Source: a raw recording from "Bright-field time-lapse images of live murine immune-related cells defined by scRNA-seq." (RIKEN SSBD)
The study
The depositors filmed single live mouse cells, then isolated each with an automated cell picker and profiled it by single-cell RNA sequencing, which gave its type. One set covers three cell lines (T cell, leukemia, hematopoietic progenitor), the other primary blood mononuclear cells.

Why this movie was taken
It is one of many recordings pairing a cell's bright-field images with its sequenced type. This cell was assigned to the leukemia line; the lines were apparently imaged as a mixture (inferred from the file name). No treatment, stimulus or control is recorded; medium, temperature and substrate are unknown. Greyscale transmitted light, Nikon Ti2-E, 20x objective, one focal plane; brightness is optical contrast and depends on focus, with no reporter. 30 frames, 1 min apart, 0 to 29 min. The field is a 32 x 32 µm crop, 0.08 µm per pixel as shown, enlarged 4x from 100 x 100 px, so fine detail is limited. Contrast is fixed; no frames were dropped or averaged. The crop appears re-centred on the cell in each frame (inferred), so travel cannot be measured.

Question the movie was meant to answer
What do this cell's outline, size and internal texture look like over 29 min, and do they change?

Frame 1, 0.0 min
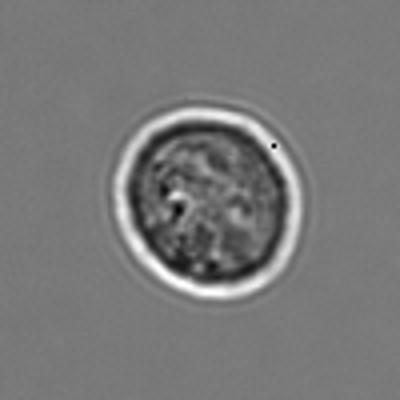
This is a single mouse leukemia cell, assigned to that line by the RNA sequencing that followed filming. Blood-lineage cells of this kind usually grow in suspension. Beneath the plasma membrane, an actomyosin cortex pulls against the pressure of the cytoplasm, rounding up a cell that is not gripping a surface. Inside, a large nucleus typically leaves limited room for mitochondria, lysosomes, vesicles and lipid droplets, which motors and diffusion keep moving. With no stimulus recorded, the experiment asks how much shape, size and internal organisation vary by themselves over half an hour, for comparison with the cell's transcriptome.

At the start the cell is rounded and appears intact. Its edge is smooth and refractile, only slightly out of round and about 13 µm across, with no bleb, pseudopod or cleavage furrow, so it is neither visibly crawling nor dividing in two. The cytoplasm is unevenly organised: compact, strongly refracting bodies, probably vesicles, lysosomes or lipid droplets, gather toward one side and part of the margin, while the opposite side is more even and may hold much of the nucleus. No nuclear envelope or condensed chromosomes can be identified, so the cell-cycle stage is open, and viability cannot be proved from one frame.

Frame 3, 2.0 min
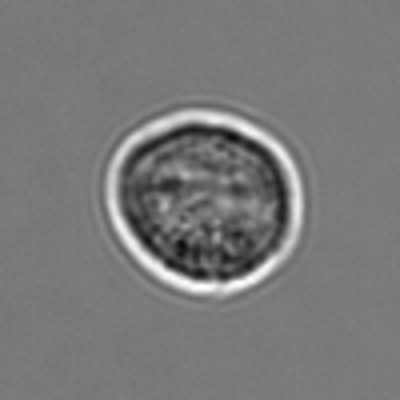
The cell keeps changing shape around a roughly constant projected size, probably because its actomyosin cortex tightens in some places and relaxes in others while cytoplasmic pressure pushes back. In the first minute it becomes egg-shaped; a minute later its long axis points about 50° away from the earlier one and its once-smooth edge has shallow flattened stretches meeting at blunt corners. These changes fit a living cell with an active cortex, but rolling of a loosely held, out-of-round cell would also alter its silhouette.

The organelles also shift within a minute or two: the compact refractile bodies on one flank first spread into a string of granules along that margin, and now granules are densest at the adjoining pole. They shift the same way round the cell as the long axis swings, so a partial roll is a serious alternative to transport, or to cytoplasm carried along by the deforming cortex; focus alters how sharply single granules show. A tiny break in the rim at that pole, seen once, is too small to call a protrusion. No bleb or furrow has formed.

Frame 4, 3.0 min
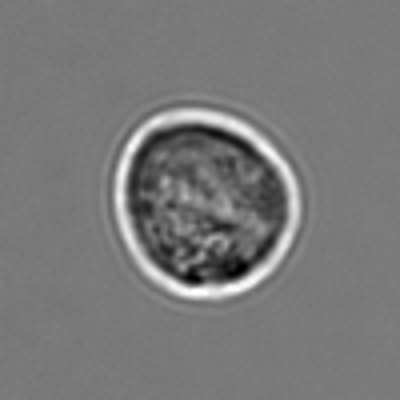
The cell keeps its granule-rich pole while the cortex elsewhere goes on changing shape. Over this minute it becomes slightly narrower across its former long axis, and one long flank flattens into a straight stretch ending at a rounded shoulder. Most of the blunt corners soften, so these deformations last only about a minute. Local differences in actomyosin tension could produce this without any net growth or shrinkage, and the projected size is nearly unchanged.

The refractile bodies stay at the same pole, now as coarser, darker clumps against the margin with curved, brighter structures just inward. That persistence makes a large in-plane roll less likely in this interval, though tilting or a focus change could alter their contrast. In many blood-lineage cells, vesicles and mitochondria gather around the centrosome beside the nucleus, so this may be such a cluster, but neither landmark is identifiable. The tiny rim break has largely closed, and nothing protrudes there.

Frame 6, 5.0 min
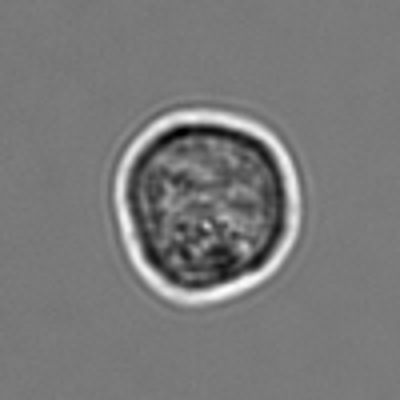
The cortex keeps remodelling, and the granule-rich pole now pushes out as a broad, blunt bulge. By 4 min the cell is polygonal, with two straight flanks converging on that pole. A minute later the pole is rounder and leans to one side, and one adjoining flank is slightly indented. The long flank that was straight at 3 min has bowed outward again. Uneven actomyosin tension could displace cytoplasm this way at nearly constant projected size, although tilting could also change the outline.

The refractile bodies stay in this half of the cell but no longer press against the margin: a thin, clump-poor layer now separates the darkest ones from the rim. The membrane may have advanced ahead of the organelles, or transport may have drawn them inward; a focus shift could exaggerate the gap. Their continued clustering supports a lasting internal asymmetry. The bulge is too broad and shallow to call a bleb or pseudopod, and no furrow has formed.

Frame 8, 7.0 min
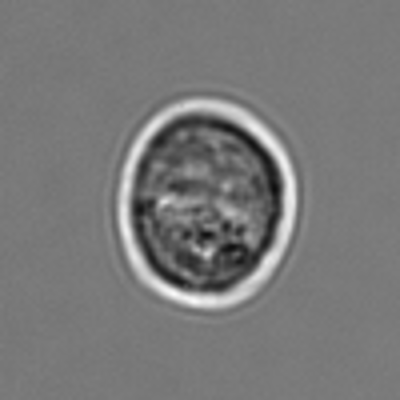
The cortex takes the granule-rich pole through another quick shape change, then settles into a smoother oval. At 6 min the leaning bulge seen a minute earlier has given way to a broad, flattened base with a blunt corner and a small step in the rim on one side, while the opposite flank bulges. By 7 min the base is rounded again and the cell is slightly longer from pole to pole and narrower across, at nearly the same projected size. This fits local actomyosin contractions that relax within about a minute, with cytoplasm redistributing rather than the cell growing, though a tilt could contribute.

The refractile granules keep to the same half, repositioning among themselves, so the internal asymmetry outlasts the surface deformations. Near that pole a dark-edged, rounded structure about 2 µm wide now stands out; it may be a vacuole or large vesicle, or overlapping granules brought into focus. No furrow or sustained protrusion has formed.

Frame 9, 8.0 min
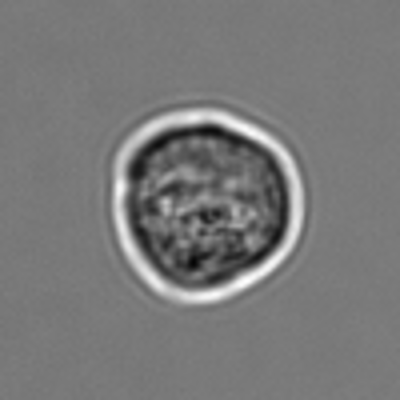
The cortex reverses the previous minute's elongation: the cell shortens from pole to pole and widens by a similar amount, so its projected area hardly changes. The smooth oval becomes blunt-cornered again, with straightened flanks converging on the granule-rich pole, another flattened stretch on the far side and a slight nick in one lateral margin. Uneven actomyosin tension pushing cytoplasm sideways would explain this, and the return of corners suggests repeated bouts of contraction and relaxation. Some tilt remains possible.

The granules keep to the same half but rearrange. A compact dark group now lies nearer the cell's middle, roughly 1 µm farther from the pole if it is the same group as before, while another dark clump sits close to the pole. Transport or cytoplasm squeezed by the cortex could move them. The rounded, dark-edged structure is no longer recognisable, which favours overlapping granules or a focus effect over a stable vacuole. The nick is too shallow to be a cleavage furrow.

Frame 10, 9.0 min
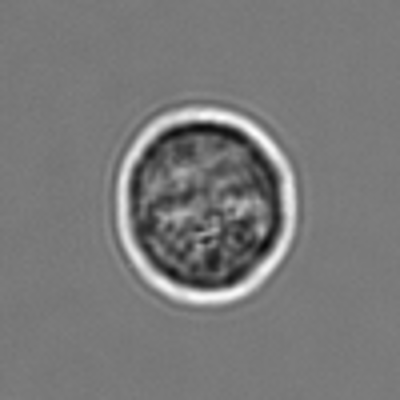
The cell narrows by about 1 µm across while its pole-to-pole length hardly changes, so this time the cortex does not simply exchange width for length. Both flanks draw inward, the lateral nick flattens out, and the granule-rich pole becomes more evenly rounded, leaving an upright oval with a few blunt angles. The projected area falls by roughly 4%, but that need not mean lost volume: flank contraction could make the cell taller along the viewing axis, and tilting could do the same. The nick's loss within a minute supports a transient cortical dent, not the start of a furrow.

The contents also turn in the plane of view, by about 15° and mostly as one block: the textures of the granule-rich half and of the far half shift the same way round. The whole loosely held cell may have rocked, or the interior may have swung beneath a cortex that was changing shape; the outline does not show a matching turn. Within that turn the compact central group is harder to recognise, with smaller granules toward both flanks, so local transport, squeezed cytoplasm or focus also contributes. A ring-like feature about 2 µm wide beside the cluster may be a vesicle or overlapping granules; it cannot be matched to the 7 min structure.

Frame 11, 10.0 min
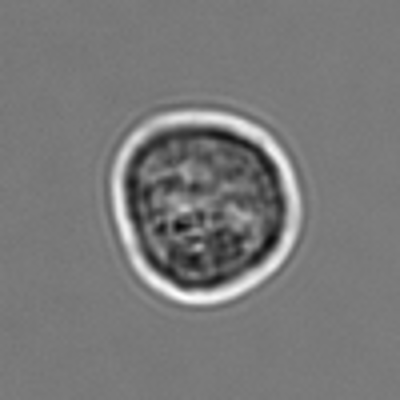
The contents swing back by about 18°, again as one block, and the cell returns close to the orientation and tapered shape it had at 8 min. Both halves of the interior take part, so a loosely held cell probably rocked and recovered; a swing of the interior inside a reshaping cortex is also possible. The cell meanwhile widens by about 0.8 µm while its pole-to-pole length shortens by 0.2–0.3 µm, so most of the projected area lost a minute ago comes back. This rebound fits a reversible change in cell height or tilt better than volume loss. The granule-rich pole narrows to a blunt, off-centre tip between two straightened flanks, one side bulges outward, and the far end broadens and flattens.

Much of the apparent regrouping of the refractile bodies follows from this turn: the polar clump has moved sideways with it, toward the new tip, while keeping about the same distance from the margin. Two compact dark bodies that now stand out toward one flank have sharpened beyond what turning explains, through local movement or focus. The ring-like feature has dissolved into a granular patch, favouring overlapping granules over a stable vesicle.

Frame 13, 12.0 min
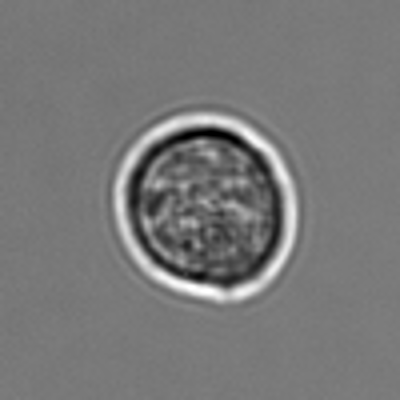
The cell becomes more compact as the cortex gives up the taper: its projected area falls by about 6% over two minutes, to its smallest value so far. Tighter cortical tension making the cell rounder and taller would do this without losing volume, although the bright rim is also narrower at 12 min, so a height or focus change could exaggerate the fall. At 11 min the blunt tip has rounded off, while a flank near the far end flattens. By 12 min that flank is curved again, another shallow dent lies across from it, and the granule-rich pole carries a small point with a thinned rim, on the other side of the pole from the 10 min tip. Such a cusp may be a local cortical pucker, like the brief rim break at 2 min; it is too small to call a bleb or furrow.

The coarse refractile bodies become less distinct. The dark pair gives way to one clump nearer the pole at 11 min, then to a small granule amid finer texture, with an elongated dark body beside one flank. Texture contrast between the two halves has nearly vanished by 12 min, through either dispersal or organelles leaving focus as the cell tilts or changes height; the darker inner margin at the far end makes an optical contribution likely.

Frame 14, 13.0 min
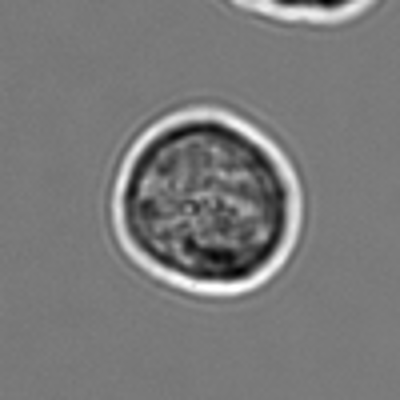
The cortex smooths out the pucker at the granule-rich pole within a minute: the small point and thinned rim are gone, and the pole is now broad and slightly flattened. The dent on the flank near the far end opens into a straight stretch. The cell widens by roughly 0.5 µm while its length barely changes, and its projected area stays small, so the pucker was probably a brief cortical deformation.

A dark, elongated clump about 3 µm long reappears just inside this pole, beside the small granule seen at 12 min. Its quick return, with a thinner dark margin at the far end, suggests that tilt or focus hid the cluster rather than that it lastingly dispersed, though regrouping remains possible. A ring about 1.5 µm wide near mid-cell may be a vesicle.

A neighbouring cell comes into view about 8 µm away, rim to rim. Either cell may have drifted or moved; they do not touch.

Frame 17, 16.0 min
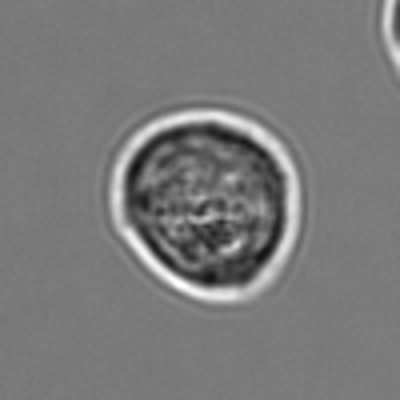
The cell first contracts to its smallest outline so far, then spreads again as the cortex draws the granule-rich pole back into a taper. Projected area falls by about 4% to a minimum at 14 min and rises by about 8% by 16 min. Such changes fit a compact, taller cell relaxing into a flatter one better than gain of volume, though focus and tilt may contribute. By 15 min, the flank near the far end is straight down to a lateral corner. A minute later this flank has rounded, while the opposite flank is flat for about 7 µm toward the pole, starting at a sharp shoulder. Tension has probably shifted around the cortex. Beside the tip the rim is fainter and broader, perhaps a sloping or slightly bulging membrane, but no clear bleb or furrow forms.

The dark elongated clump splits into separate bodies by 14 min. By 16 min finer granules lie inward of the pole, leaving its tip relatively clear, so the cluster loosens while the asymmetry persists.

The neighbour shifts around this cell without contact, and the visible gap widens from about 9 µm at 14 min to 11–12 µm; either cell may have moved.

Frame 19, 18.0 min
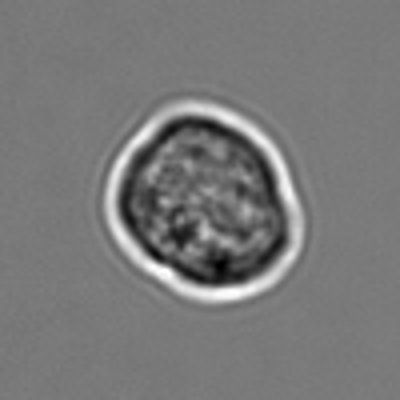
The cell flattens and spreads to its largest outline so far while its cortex pulls inward at separate places, making this one of its most lobed shapes yet. Projected area rises by about 5% over these two minutes, to roughly 13% above its 14 min low. A relaxing, flattening cell would do this faster than growth could, but focus and tilt may add to it. At 17 min the granule-rich pole is blunter and the cell wider and polygonal, with the rim beside the old tip crisp again, so the faint edge at 16 min was not a lasting bleb. By 18 min two shallow dents, one beside the pole and one on the opposite lateral flank, together with a straightened stretch, set off a rounded knob at the far end, a lateral bulge and a broad polar base. Patchy actomyosin contraction pushing cytoplasm between the dents would explain this, although rolling could bring different contours into profile. The dents do not form a continuous cleavage furrow.

The finer granules give way to a coarse dark clump about 2 µm wide beside one flank and a compact body near the pole. Regrouping is likely, but a focus or height change could merge granules optically. The neighbour is out of view from 17 min; which cell moved is unknown.

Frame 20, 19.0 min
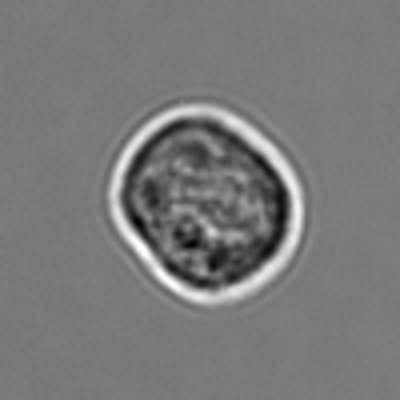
The cortex redistributes its inward pulls within a minute rather than simply releasing them. The lateral dent is gone, and the far-end knob and lateral bulge have merged into a four-cornered outline. The dent beside the granule-rich pole has instead broadened into a long, faintly indented flank, and the opposite flank is nearly straight too, so tension has probably spread along both. The broad polar base has narrowed to a blunt end. Projected area falls by 3–4% from its peak, as might follow if squeezing made the cell slightly taller. The loss of the lateral dent and the absence of a matched pair of indentations argue against an early cleavage furrow.

The main refractile bodies keep their relative positions, turning together by less than 10°, so a large roll is an unlikely cause of this change, though a small tilt remains possible. The coarse clump beside the flank now resolves into dark granules around a paler centre, about 2 µm across; this could be a granule cluster or a vesicle. The polar body separates slightly from the margin, either moved inward or left behind as the membrane advanced. A dark body along the other part of that flank is clearer, possibly only through focus.

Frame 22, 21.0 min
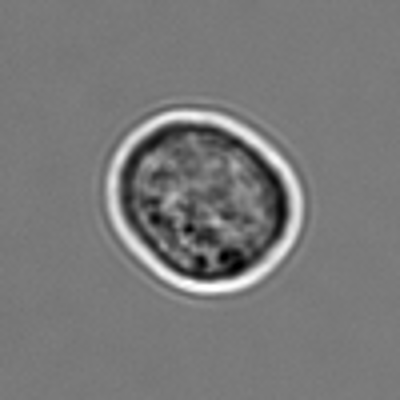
The cortex rounds off the four-cornered outline, then shortens the cell from pole to pole. By 20 min the blunt granule-rich pole has become a broad curve at slightly reduced width. A minute later that width returns as the cell shortens by about 1 µm, with the flank beside the pole and the flank opposite it still flattened. Cytoplasm has probably been pushed sideways by shifting cortical tension, but the exchange is incomplete: projected area falls by about 4% in that minute, so the cell may also have become taller or tilted. No furrow or protrusion forms.

The refractile bodies stay in the same half but spread along its margin: at 20 min granules string out beside one flank, and by 21 min several separate, compact dark bodies lie there, with the largest group against the polar margin. Transport, carriage by the cortex and focus may all contribute. The pale-centred structure stretches into an oval, then gives way to a granule and a diffuse patch, favouring a loose cluster over a stable vesicle. The far half is now finer-textured, perhaps over the nucleus, but no envelope is resolved.

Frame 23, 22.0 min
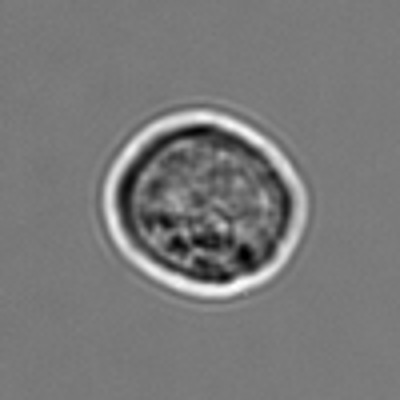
The cortex breaks the smooth outline again, drawing in a small step at the granule-rich pole while a lateral corner becomes blunter and more prominent. The step resembles the brief rim irregularities at 2, 6 and 12 min, so this pole may be a recurring site of local actomyosin puckering, though a membrane fold tilting into profile could look similar. It is too small and one-sided to be a furrow. The cell also widens by about 0.5 µm while its length rises by less than 0.2 µm. That gain of about 4% in projected area fits slight flattening or a focus change better than growth within a minute.

The refractile bodies coarsen into a band across the granule-rich half: the diffuse patch of a minute ago is now a dark clump about 3 µm wide, flanked by separate bodies, and the group at the polar margin has become one compact body beside the step. The contents turn together by about 10° in this minute, so part of the shift along the margin is carriage; clustering by transport is plausible for the rest, and focus may merge or darken granules. The far half stays finely textured, supporting a lasting internal asymmetry.

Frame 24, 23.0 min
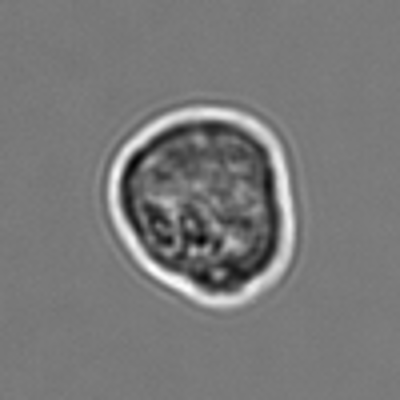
The cortex draws in the flank that carried the prominent lateral corner and pushes cytoplasm toward the granule-rich pole. The corner gives way to a nearly straight, slightly indented flank, and the cell narrows by about 1.2 µm while lengthening by just over 1 µm, at nearly unchanged area. The small step at the pole becomes a blunt knob about 5 µm wide, set between shallow, concave shoulders. Actomyosin contraction beside this pole could squeeze cytoplasm into such a bulge, though tilt may contribute. Refractile material extends into the knob, with a pale spot between dark bodies. A T-cell-line cell filmed the same way pushes out bleb-like lobes that are nearly free of granules, so this knob looks more like a displaced lobe of cytoplasm. The shoulders are too shallow to call a furrow.

The contents also turn by about 12°, opposite to the previous minute. That turn would carry the compact body that lay beside the step into the knob, and it leaves the other dark bodies in roughly their former arrangement. The coarse band resolves into two loops with paler centres, each about 2 µm across. They may be vesicles or granules arranged around clear cytoplasm, but focus can also make dark clumps look ring-like. The far half remains finely textured, so the internal asymmetry persists.

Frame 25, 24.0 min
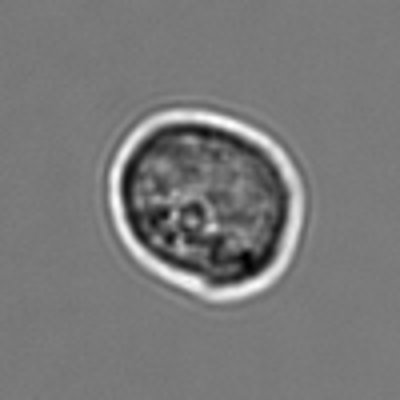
The cortex lets the knob at the granule-rich pole merge back into the cell body within a minute, as the flank that had drawn in bows outward again. The cell widens by about 0.6 µm and shortens by about 0.7 µm, so cytoplasm has probably flowed back as tension beside the pole relaxed; a slight tilt could contribute. The recovery is uneven: one shoulder of the knob fills out, while the other remains as a small, sharp step much like the one at 22 min, suggesting a lingering pucker or fold. The next stretch of flank, toward the far end, flattens, so tension may have shifted there. The step remains one-sided, so it is not a furrow.

Of the two pale-centred loops, one persists as a clearer ring about 2 µm wide, making a vesicle or stable granule cluster somewhat more likely; the other breaks into separate granules. The knob's pale spot is gone, and a dark body now lies against the polar margin, perhaps carried there by the returning cytoplasm.

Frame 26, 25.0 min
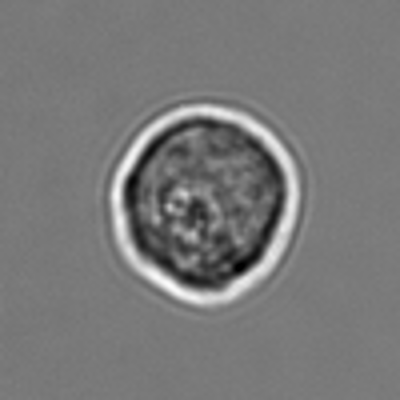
The cortex smooths out the one-sided step at the granule-rich pole and draws this end into a more symmetrical, blunt taper. The cell lengthens by roughly 0.7 µm and narrows by about 0.5 µm, with little net change in projected size, as if tightening flanks squeezed cytoplasm toward the pole. Two flattened, slightly indented shoulders now flank the tip, and a shallow corner forms on one lateral flank. The step lasted only a minute or two, so it fits a transient pucker or fold. The taper resembles those at 4, 8, 10 and 16 min, supporting repeated cortical tightening there, although a small tilt could contribute.

The granules beside one flank lose contrast, while a curved dark body and an adjacent bright ring around a dark centre occupy the former loop region. If the ring is the earlier pale-centred loop, its contrast has reversed, pointing to a focus or height change; this weakens the case for a stable vesicle. The dark body at the polar margin persists, flattened against an indented shoulder.

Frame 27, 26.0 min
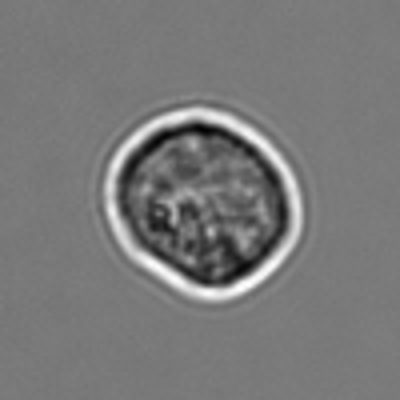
The cortex reverses the last minute's elongation: the cell widens by about 0.7 µm and shortens by about 0.6 µm, so its projected size hardly changes. The granule-rich pole keeps its taper but becomes broader-angled. One indented shoulder fills out into a nearly straight flank, while the other stays slightly drawn in, and cytoplasm has probably moved sideways into the now fuller lateral margins. The earlier lateral corner rounds off as a shallow angle forms at the far end, consistent with tension shifting around the cortex, although tilt could contribute. No furrow or protrusion forms.

The refractile bodies beside one flank regain contrast as a dark ring around a pale centre, about 2 µm wide. It lies roughly 1 µm closer to the flank than the bright ring of a minute ago, so it may be that structure with its contrast reversed by focus, or a neighbouring granule cluster. The dark body at the polar margin now extends inward as a wedge, while the far half stays finely textured.

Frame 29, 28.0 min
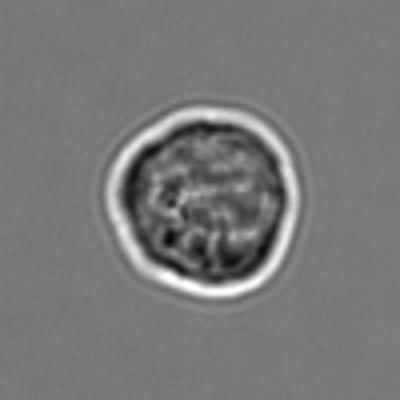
The cortex opens the taper at the granule-rich pole into a broad, blunt base and shifts its inward pull toward the far end. By 27 min the pole has flattened, the cell is about 0.4 µm shorter, and a distinct corner stands at the far end. A minute later that corner has become a shallow dent, the cell has narrowed by about 0.6 µm, and a blunt shoulder remains beside the pole, leaving a nearly equidimensional outline. Moving actomyosin tension fits this sequence, though tilt could contribute. The dent is too shallow and one-sided to be a furrow.

The polar wedge condenses into a dark clump set in from the margin, then a broader patch nearer it. A dark ring appears a little over 1 µm farther from the pole than the one at 26 min, then resolves into two dark granules inside a bright border. A neighbouring granule barely shifts between 26 and 27 min, favouring local rearrangement over a large roll. If these are one structure, a loose cluster seems likelier than a single vesicle; focus could mimic the change.

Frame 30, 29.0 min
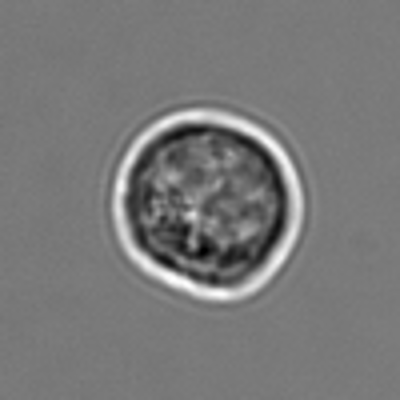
The cortex fills out the dent at the far end within a minute, leaving that half a smooth arc, and tightens again around the granule-rich pole. The broad base there becomes a blunt, off-centre corner between two straightened flanks, while projected size hardly changes. This fits actomyosin tension moving back toward the pole, though tilt could contribute.

Two dark bodies remain near the pole, now with a clearer, granule-poor layer between them and the tip, as at 5 min. The bright-bordered granule pair gives way to fine speckles beside one flank, and the dark granule nearby to a streaky patch. A loose cluster dispersing would explain this, but so could defocus.

Over 29 min most dents, corners and bulges recover within minutes, but one does not: since 16 min the flank beside the granule-rich pole has stayed flattened or indented, so part of the shape now lasts. The granule asymmetry largely persists too, and there is no sustained growth, completed division or lasting protrusion. That suggests a living cell with an active cortex. It is not typical of the leukemia-line cells sampled here: three others filmed the same way are irregular or elongated, with lobes, ruffles or a tail, whereas this one stays compact.

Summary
This rounded leukemia-line cell behaves like a pressurised cytoplasm inside a contractile shell. Probably, actomyosin in the cortex tightens locally, cytoplasm moves toward slacker regions, and the outline recovers as tension relaxes or shifts; neither actin nor myosin was imaged. The smooth, slightly oval cell at 0 min becomes blunt-cornered by 2 min, then alternates between rounded, polygonal and tapered forms. The granule-rich pole tapers at 4, 8, 10, 16 and 25 min. Two dents appear at 18 min and a knob forms at 23 min and merges back by 24 min. From 16 min, however, the flank beside the granule-rich pole stays flattened or indented, so not every deformation is brief. The cell ends nearly round, with one blunt polar corner, at 29 min.

Refractile bodies, probably vesicles, lysosomes or lipid droplets, lie along one flank and margin at 0 min. From 2 min they mostly keep to one half, becoming indistinct at 12 min and most one-sided at 20–24 min. Some of their regrouping is the contents turning as a block: about 15° one way by 9 min and 18° back by 10 min, with smaller turns at 22–23 min. Transport, cortical deformation, tilt and focus could account for the rest.

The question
The movie answers this partly. Outline: clearly yes, it changes from minute to minute; only the cause is uncertain. Size: the cell body stays about 13 µm across, and the 0 and 29 min frames show no net growth or shrinkage. In between, projected area falls about 10% from 7 to 14 min, rises about 13% to a peak at 18 min, and drops 8% by 21 min. One focal plane cannot separate flattening, tilt or focus from volume. Texture: granules rearrange repeatedly while the far half usually stays finer, although focus and tilt limit tracking. No completed division or lasting protrusion occurs. Three other leukemia-line cells filmed the same way are irregular or elongated, with lobes, ruffles or a tail, so this compact form is not typical of that small sample. It may be an unattached, unpolarised state; a wrong type assignment cannot be excluded.

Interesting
1. The granule-rich pole repeatedly tapers or puckers (4, 8, 10, 12, 16, 22–25 min), and most of the sharpest corners of the outline lie there. It may be a contractile pole, perhaps an early uropod-like polarity; in human chronic lymphocytic leukemia, some cells polarise spontaneously with a uropod and some round ones already sort uropod and front markers (PMC7010256). Confidence is moderate for the recurrence, low for the cause. Imaging labelled myosin II and F-actin in 3D, with and without blebbistatin, would test this and separate contraction from tilt.

2. The granule cluster largely outlasts the surface deformations and can turn together with the rest of the interior. Organelles may be anchored around the centrosome, which in resting lymphocytes is tethered to the nucleus (PMC4802043), or a large nucleus may confine them to one side. Confidence is moderate for the asymmetry and the turns, low for either mechanism. Labelling DNA, centrosomes and lysosomes, then depolymerising microtubules, could distinguish these.

3. The 23 min knob contains refractile material and is gone within a minute. It may be a squeezed cytoplasmic lobe rather than a classical bleb, which starts without filamentous actin (PMC3989058); bleb-like lobes of a T-cell-line cell in the same dataset are nearly granule-free. Confidence is low, because only one frame shows it. Second-scale imaging of membrane and F-actin would show whether membrane detaches from cortex.

